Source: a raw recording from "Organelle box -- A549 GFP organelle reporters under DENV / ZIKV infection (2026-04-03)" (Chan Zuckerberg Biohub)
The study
Live human lung adenocarcinoma A549 cells, each well carrying one GFP-tagged organelle marker, were imaged in 3D every 6 hours on a spinning-disk confocal, either uninfected (two wells) or infected with dengue or Zika virus.

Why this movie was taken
It is one of 9 dengue fields with this marker, all from well C2; 9 Zika fields (D2) and 16 uninfected fields (A2, B2) allow comparison. It was not chosen for what it shows and may be uneventful. Left: GFP-tagged NCLN, an endoplasmic reticulum marker, as a maximum projection that may not span the whole cell depth (gamma 0.7, fixed contrast, brightest parts can saturate). Right: label-free phase of the same field, one plane. There are 4 frames, at 0, 6, 12 and 18 h after the first; filming began a few hours after virus was added, exact delay and dose not given. Scale 0.352 µm per pixel. No channel shows which cells are infected. Cells can move, divide or detach unseen between frames. No correction for bleaching, drift or focus was added. Fields of one well may overlap and are not independent replicates.

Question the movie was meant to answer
Do the distribution or brightness of the ER marker, or the shape, number and condition of the cells, change over 18 h in a dengue-infected well, and how does this compare with the other conditions?

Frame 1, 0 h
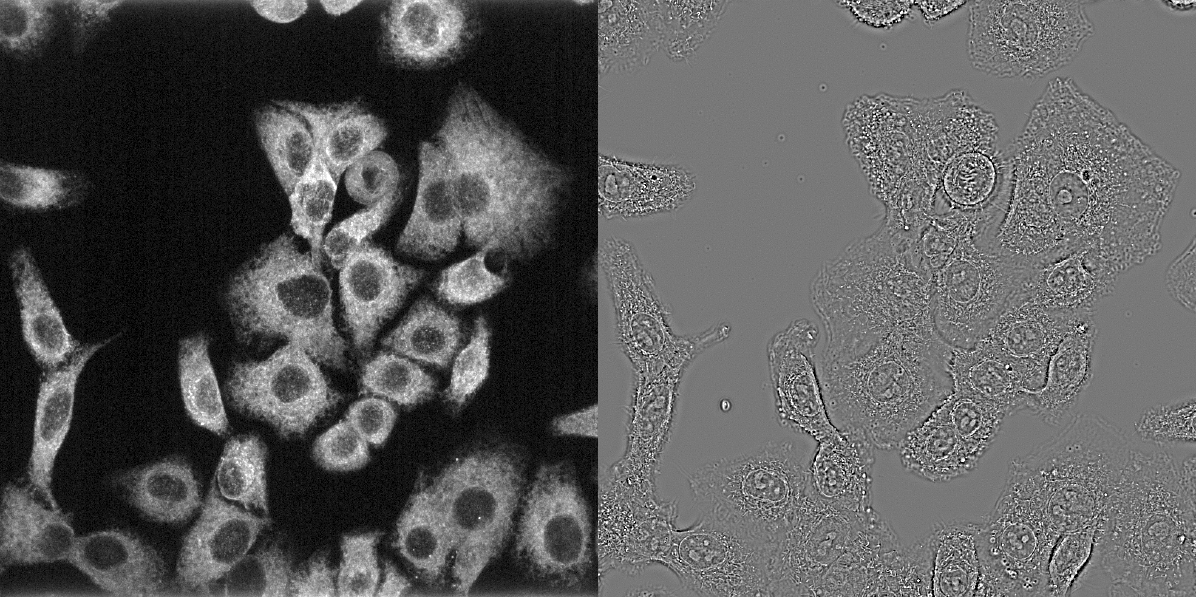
These A549 lung epithelial cells carry GFP on NCLN (nicalin), a membrane protein of the endoplasmic reticulum. In other work, nicalin belongs to a complex that helps the translocon make multi-spanning membrane proteins [PMC7505659]. Dengue depends on this organelle: its RNA is translated there into a polyprotein threaded through the ER membrane, and replication occurs in pockets of remodelled, often perinuclear ER. The movie therefore asks whether a growing infection redistributes the marker, changes its abundance or harms the cells.

A few hours after virus addition, the ER looks ordinary. NCLN fills the cytoplasm as a fine mesh, densest around the nucleus and thinning toward the spread margins, while nuclei are largely excluded. I see no consistent one-sided perinuclear mass that would suggest remodelling. Narrow, compact cells look brighter than broad, flat ones, probably partly because their ER is stacked more thickly.

Most cells are attached in islands with open space between them, and phase shows intact edges and nucleoli. Two small, touching cells at the lower edge of the central island may be recent daughters. One rounded cell at its top is most likely in mitosis: it has a smooth outline held by fine retraction fibres, no visible nucleoli, and an irregular NCLN-free centre where chromosomes would lie, although no DNA label confirms it. Infection status is unknown for every cell, so this is only a starting point.

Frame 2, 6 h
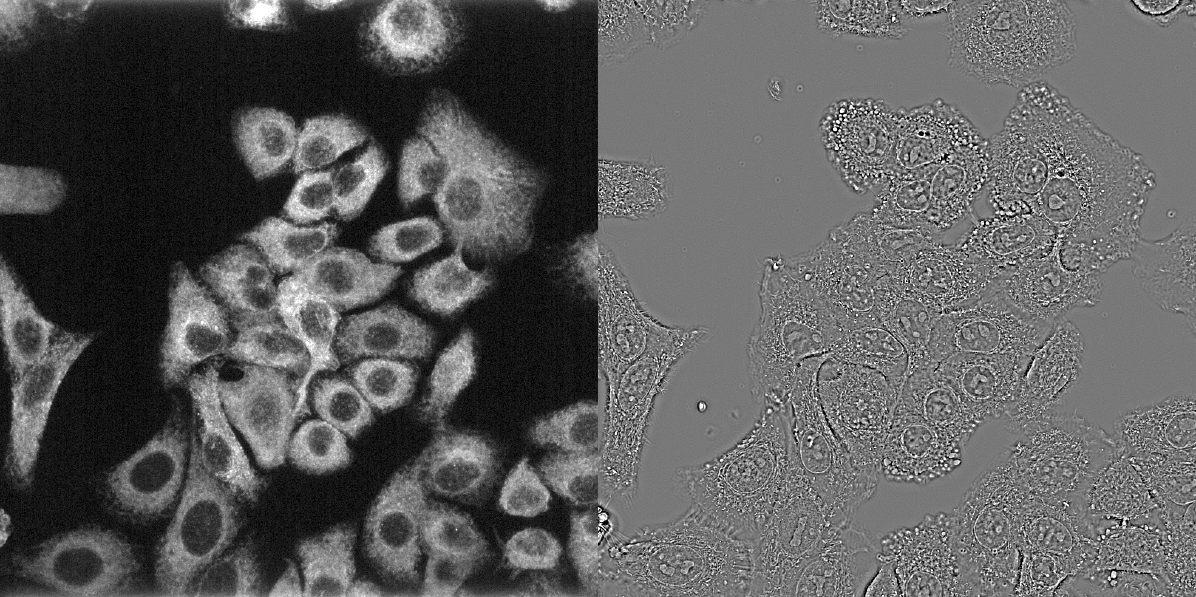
The culture is still growing and rearranging, with no clear sign that infection has reshaped its ER. The central island now holds more, mostly smaller cells: the two broad cells on its left side have given way to several compact ones. Two small, bright cells, the lower one still on fine attachment fibres, have also appeared side by side toward the lower right and could be new daughters. Division and migration probably both contribute, but six-hour gaps hide lineages. Where the rounded cell sat, two small cells now lie side by side, each with a re-formed nucleus, which supports mitosis over death. The presumed daughters at the lower edge stay neighbours, still only about 16 µm apart from centre to centre.

NCLN keeps its cytoplasmic mesh, densest near nuclei, and is not consistently brighter. In the two small lower-right cells it fills the cytoplasm around the nucleus without one dense mass. One bright, elongated cell has squeezed between neighbours, so its ER may look intense through thickness or overlap. The large flat cell's ER fans toward its margin, probably along microtubules.

Phase now shows rows of small round bodies along the margins of the upper cluster, the flat cell and the lowest cell of the island. They could be blebs or vesicle-rich margins. Uninfected wells have cells with the same margins, so they need not mean viral stress; these cells' ER looks intact.

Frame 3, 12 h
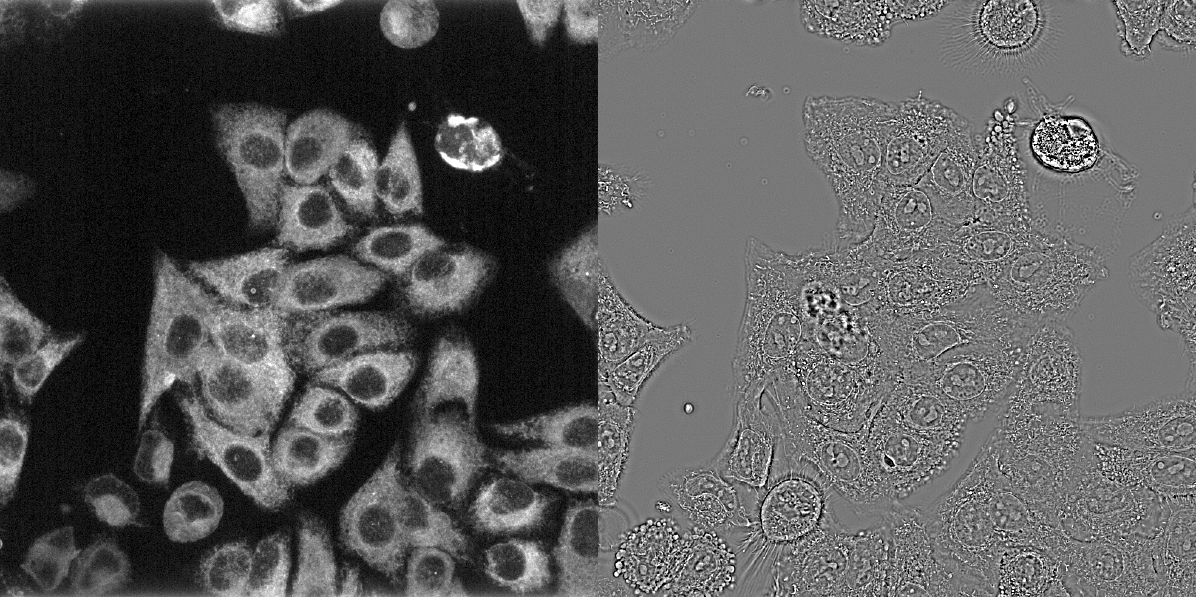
The ER has reorganised in a minority of cells, and one cell has collapsed. In two compact cells toward the lower right, NCLN now forms a dense mass or crescent on one side of the nucleus, leaving only a thin rim on the other. They lie where the two small cells with more even ER lay six hours earlier, so they are probably the same cells. Two small, dimmer lower-left cells hold an even sharper juxtanuclear block with little NCLN elsewhere. In other work, flaviviruses, dengue included, gather ER into perinuclear replication compartments [PMC10754076], and Zika and West Nile replication sites cluster on one side of the A549 nucleus [PMC13288479]. Infection is therefore a good candidate, but no channel reports it, and uninfected cells can also hold most of their ER beside an off-centre nucleus.

The large flat cell beside the upper cluster is gone; a rounded, refractile cell sits there, with torn processes and fragments around it. Its NCLN is compacted into very bright clumps around dark, vacuole-like spaces, so the intensity probably reflects ER collapse and rounding rather than more protein. It is probably the flat cell dying, since a small pointed cell still lies where its neighbour was. One death cannot be assigned to virus.

Two other rounded cells, at the top and lower left, have moderate NCLN and radial retraction fibres, favouring mitotic rounding.

The bright elongated cell is no longer identifiable. Refractile clumps near its former place could be remains, though they have no bright NCLN counterpart.

Most of the upper cluster has spread with smoother edges, but the cell nearest the dying one has large blebs; beaded margins also mark two lower-left cells. Most central cells keep an ordinary mesh.

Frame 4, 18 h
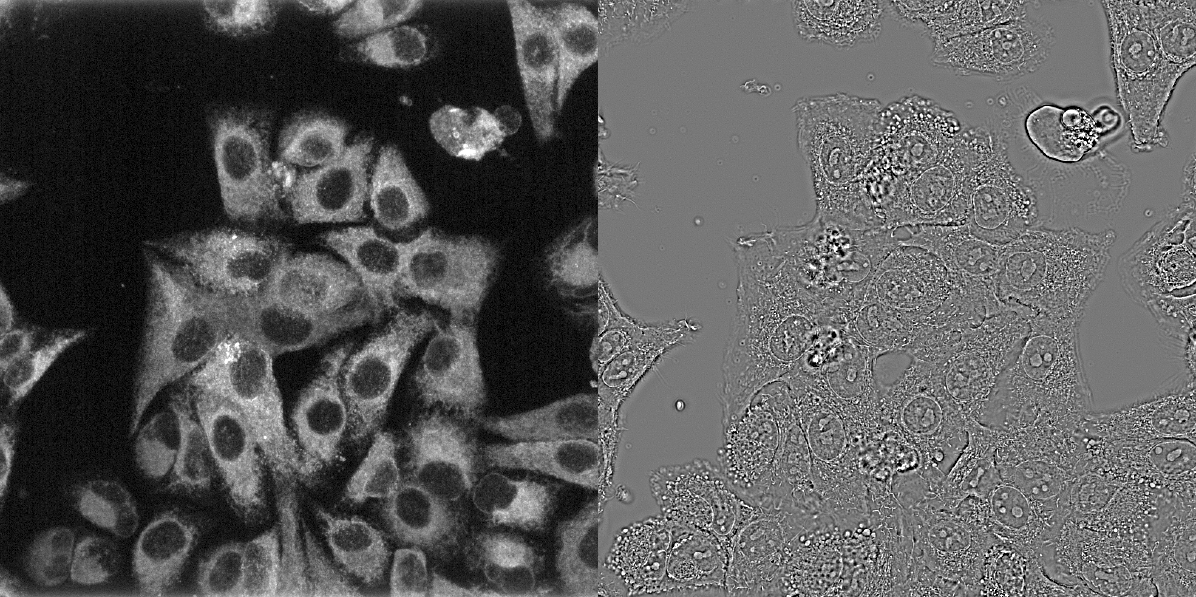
One-sided ER is now present in more cells. The two lower-right cells keep a bright NCLN mass beside a nucleus outlined on its far side by only the thin nuclear-envelope line. Both lower-left cells keep their sharp juxtanuclear blocks, and another beside them now has one. Persistence in four probable cells over six hours argues against chance overlap and for a stable rearrangement. Flavivirus replication compartments are a plausible cause, but an off-centre nucleus with polarised ER also occurs in uninfected wells, so infection is not shown.

The rounded cell at the top has been replaced by two attached cells, supporting mitosis; both carry a dense NCLN mass on one side of the nucleus. The lower-left rounded cell is also gone, with spread cells nearby, but its daughters cannot be assigned.

The dying cell beside the upper cluster has moved to a later stage: it carries a smooth, ballooned compartment next to compact fragments, and NCLN remains brightest in the clumps. Loss of membrane and volume control, as in secondary necrosis, would explain this.

Refractile clusters now lie at about four places in the central and upper islands, and at least two coincide with bright NCLN granules. The 12 h clumps lacked such a match, perhaps because they sat above the projected depth. Cell remains being carried or engulfed by neighbours is my best guess; vacuoles or degradative bodies inside stressed cells are alternatives. Similar granular patches occur over uninfected cells.

Beaded margins are back on part of the upper cluster and are prominent on the lower-left cells, some of which have compacted ER. Most central cells keep an ordinary mesh while spreading and opening gaps.

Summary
NCLN (nicalin) marks the ER, where membrane proteins are inserted and where dengue, in other work, translates its polyprotein and builds replication sites. At 0 h the A549 cells held an ordinary NCLN mesh, dense around the nucleus and thin at spread margins. By 6 h the central island contained more, smaller cells, and two cells lay where a rounded, probably mitotic one had been. At 12 h two more cells had rounded up on retraction fibres; by 18 h two attached cells occupied the upper one's place. Growth and rearrangement therefore continued.

From 12 h, a minority of cells reorganised their ER. Two lower-right cells, probably the pair whose ER was more even at 6 h, and two small lower-left cells gathered NCLN into a dense mass on one side of the nucleus. These persisted to 18 h, when about seven cells showed the pattern, including both that replaced the upper rounded cell. Most central cells kept their mesh.

One cell, probably the large flat one, had collapsed by 12 h, its NCLN condensed into bright clumps around dark spaces. By 18 h it had a ballooned compartment, suggesting lost membrane and volume control. Refractile clusters appeared at 12 h and in more places by 18 h, some matching bright NCLN granules.

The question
Yes for distribution in a minority of cells; the link to dengue is suggestive, not shown. Compact one-sided NCLN masses were absent by eye at 0 and 6 h, present in about four cells at 12 h and about seven at 18 h. Another field of the same dengue well shows similar masses at 12 and 18 h, and one Zika field has a few by 18 h. Three uninfected fields from two wells also contain cells with ER piled beside an off-centre nucleus, some already in the first frame, and the contrast of the masses overlapped between conditions. What looks different in the dengue fields is the late appearance of sharply bounded masses with little NCLN elsewhere. That judgement is by eye; two automated measures tried did not separate the conditions.

Overall NCLN brightness fell by about 16% here. It fell 16–18% in the other infected fields and 9–19% in the uninfected ones, so the dimming is not specific to infection and could be bleaching or cell spreading. Cells covered more of the field at 18 h than at 0 h in all conditions. This field has one clear death; the second dengue field has several blebbed or collapsed cells by 18 h, against at most an occasional detached cell in the uninfected fields seen. Few fields, different starting densities, unseen detachment and no infection label prevent assigning any death or ER mass to dengue.

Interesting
1. One-sided NCLN masses (12–18 h, lower left, lower right and top). ER gathered around dengue replication sites is the leading explanation: such perinuclear compartments form in flavivirus infection [PMC10754076], and in A549 cells Zika and West Nile sites cluster on one side of the nucleus at the microtubule-organising centre [PMC13288479]. Normal polarity or post-mitotic ER could also contribute. The pattern is clear; its cause is moderately uncertain. Staining for double-stranded RNA, dengue NS3 and a centrosome marker in the same cells, with uninfected controls scored blind, would test it.

2. Refractile clusters with NCLN granules (12–18 h). Neighbours may be engulfing cell remains, or stressed cells may be degrading their own ER. The clusters are clear; their origin is uncertain, and granular patches also occur in uninfected fields. Confocal z-stacks, LAMP1 and LC3 staining, and mixing NCLN-GFP cells with unlabelled cells would separate uptake from self-digestion.

3. Beaded margins that come and go (upper cluster at 6 h, mostly smoother at 12 h, partly back at 18 h; lower-left cells at 12 and 18 h). Uninfected cells show them too, so ordinary cortical blebbing or vesicle-rich margins could explain them without virus. The change is clear, though individual cells were not tracked. Imaging every few minutes with an actin label and a death dye, with and without a myosin inhibitor, would identify it.

